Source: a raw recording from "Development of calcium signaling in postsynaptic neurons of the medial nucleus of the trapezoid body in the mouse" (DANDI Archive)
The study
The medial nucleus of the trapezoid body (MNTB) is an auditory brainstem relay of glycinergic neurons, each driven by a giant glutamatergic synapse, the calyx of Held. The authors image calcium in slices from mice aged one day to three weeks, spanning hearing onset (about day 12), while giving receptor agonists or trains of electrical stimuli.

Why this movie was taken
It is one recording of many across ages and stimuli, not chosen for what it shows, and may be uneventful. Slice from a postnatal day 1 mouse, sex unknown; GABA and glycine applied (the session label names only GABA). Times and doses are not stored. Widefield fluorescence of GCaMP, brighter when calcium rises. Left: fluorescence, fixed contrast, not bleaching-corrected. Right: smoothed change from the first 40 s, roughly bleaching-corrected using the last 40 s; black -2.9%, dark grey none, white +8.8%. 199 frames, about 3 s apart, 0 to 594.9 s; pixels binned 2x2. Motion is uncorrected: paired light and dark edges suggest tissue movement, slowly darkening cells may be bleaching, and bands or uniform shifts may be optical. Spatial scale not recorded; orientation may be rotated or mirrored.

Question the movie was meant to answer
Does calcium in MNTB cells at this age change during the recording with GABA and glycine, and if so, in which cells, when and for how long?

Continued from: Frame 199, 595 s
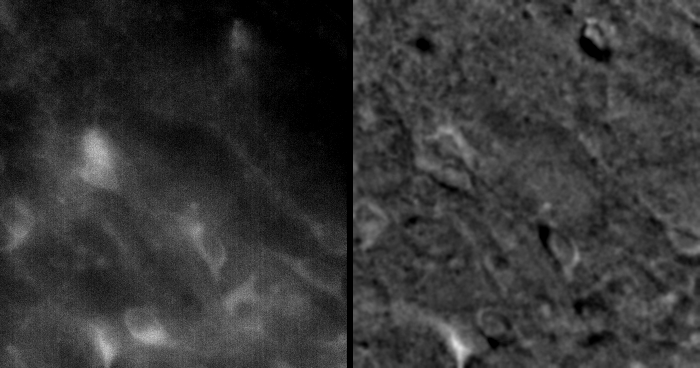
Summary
Newborn MNTB neurons receive GABA and glycine, which open chloride channels. If internal chloride is high, chloride leaves, the cell depolarizes and voltage-gated channels can admit calcium; pumps and exchangers then remove it. Here the neurons stayed near a steady level, apart from slow drift, through a mechanical jolt at 21 s that had almost fully recoiled by 27 s and left no calcium rise. Between 132 and 135 s two neurons changed together in opposite directions: the uppermost began to brighten, while the lowest began to darken, losing about a fifth of its excess over the tissue within 15 s. The ring-shaped cell dimmed weakly. The evenly filled and blurred cells followed with slow rises from about 150-156 s. The uppermost peaked near 162 s and was back at its starting level by 264-270 s. The lowest returned to its earlier level between 273 and 288 s. The blurred cell held a plateau to about 250 s, then lost almost half its gain by 300 s. The evenly filled cell peaked near 235 s and declined slowly to near baseline by 595 s. The opposite signs suggest calcium entry opened in some cells and shut off in another. The middle soma showed only edges of displacement, and the blurred cell's late brightening from about 538 s is probably focus.

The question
Yes, calcium very probably changes, though the cause is not proven. The uppermost neuron rises from 132-135 s for about 130 s; the evenly filled one from about 153 s, half-way down at about 400 s; the blurred cell probably rises from about 156 s. The lowest soma falls at 132-135 s and recovers at 273-288 s, about 140 s later. These changes fill whole cells without a jump in position. A dimmer cell at the edge of the field also gains after about 162 s but sharpens too, so it is ambiguous; small changes elsewhere could be hidden by drift. The application time is not stored. A shared onset within one 3 s sample fits agonist arrival, and three other newborn recordings given GABA and glycine turn upward across the slice at about 150-160 s, which suggests a common schedule, but a solution change could also act optically. Sudden dips at 222, 391, 439 and 514 s dim the whole slice and are not calcium.

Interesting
First, neighbouring neurons respond in opposite directions at the same moment. They may differ in internal chloride, or the lowest may have had a resting calcium entry that shunting removed. Acidification by bicarbonate leaving through GABA-A receptors could also dim GCaMP there. Confidence is moderate that the opposite changes are real and low for the cause; gramicidin perforated-patch recording with bumetanide, and a pH indicator, would test it.

Second, responses come in two groups, at about 135 s and from about 150 s, and the fall in the lowest cell ends at almost the time the uppermost has recovered. This could mark the start and end of agonist action, with deeper or differently loaded cells lagging. Confidence is low to moderate; timed local puffs at different depths would help. A long process also brightened at 123-132 s and stopped at 135 s, perhaps activity that was then silenced.

Third, the longest rise occurs in the neuron that was evenly filled from the start. Poor health or heavy GCaMP expression could slow its clearance. Confidence is low; a viability dye, ratiometric calcium imaging and a brief potassium pulse to measure recovery would help.

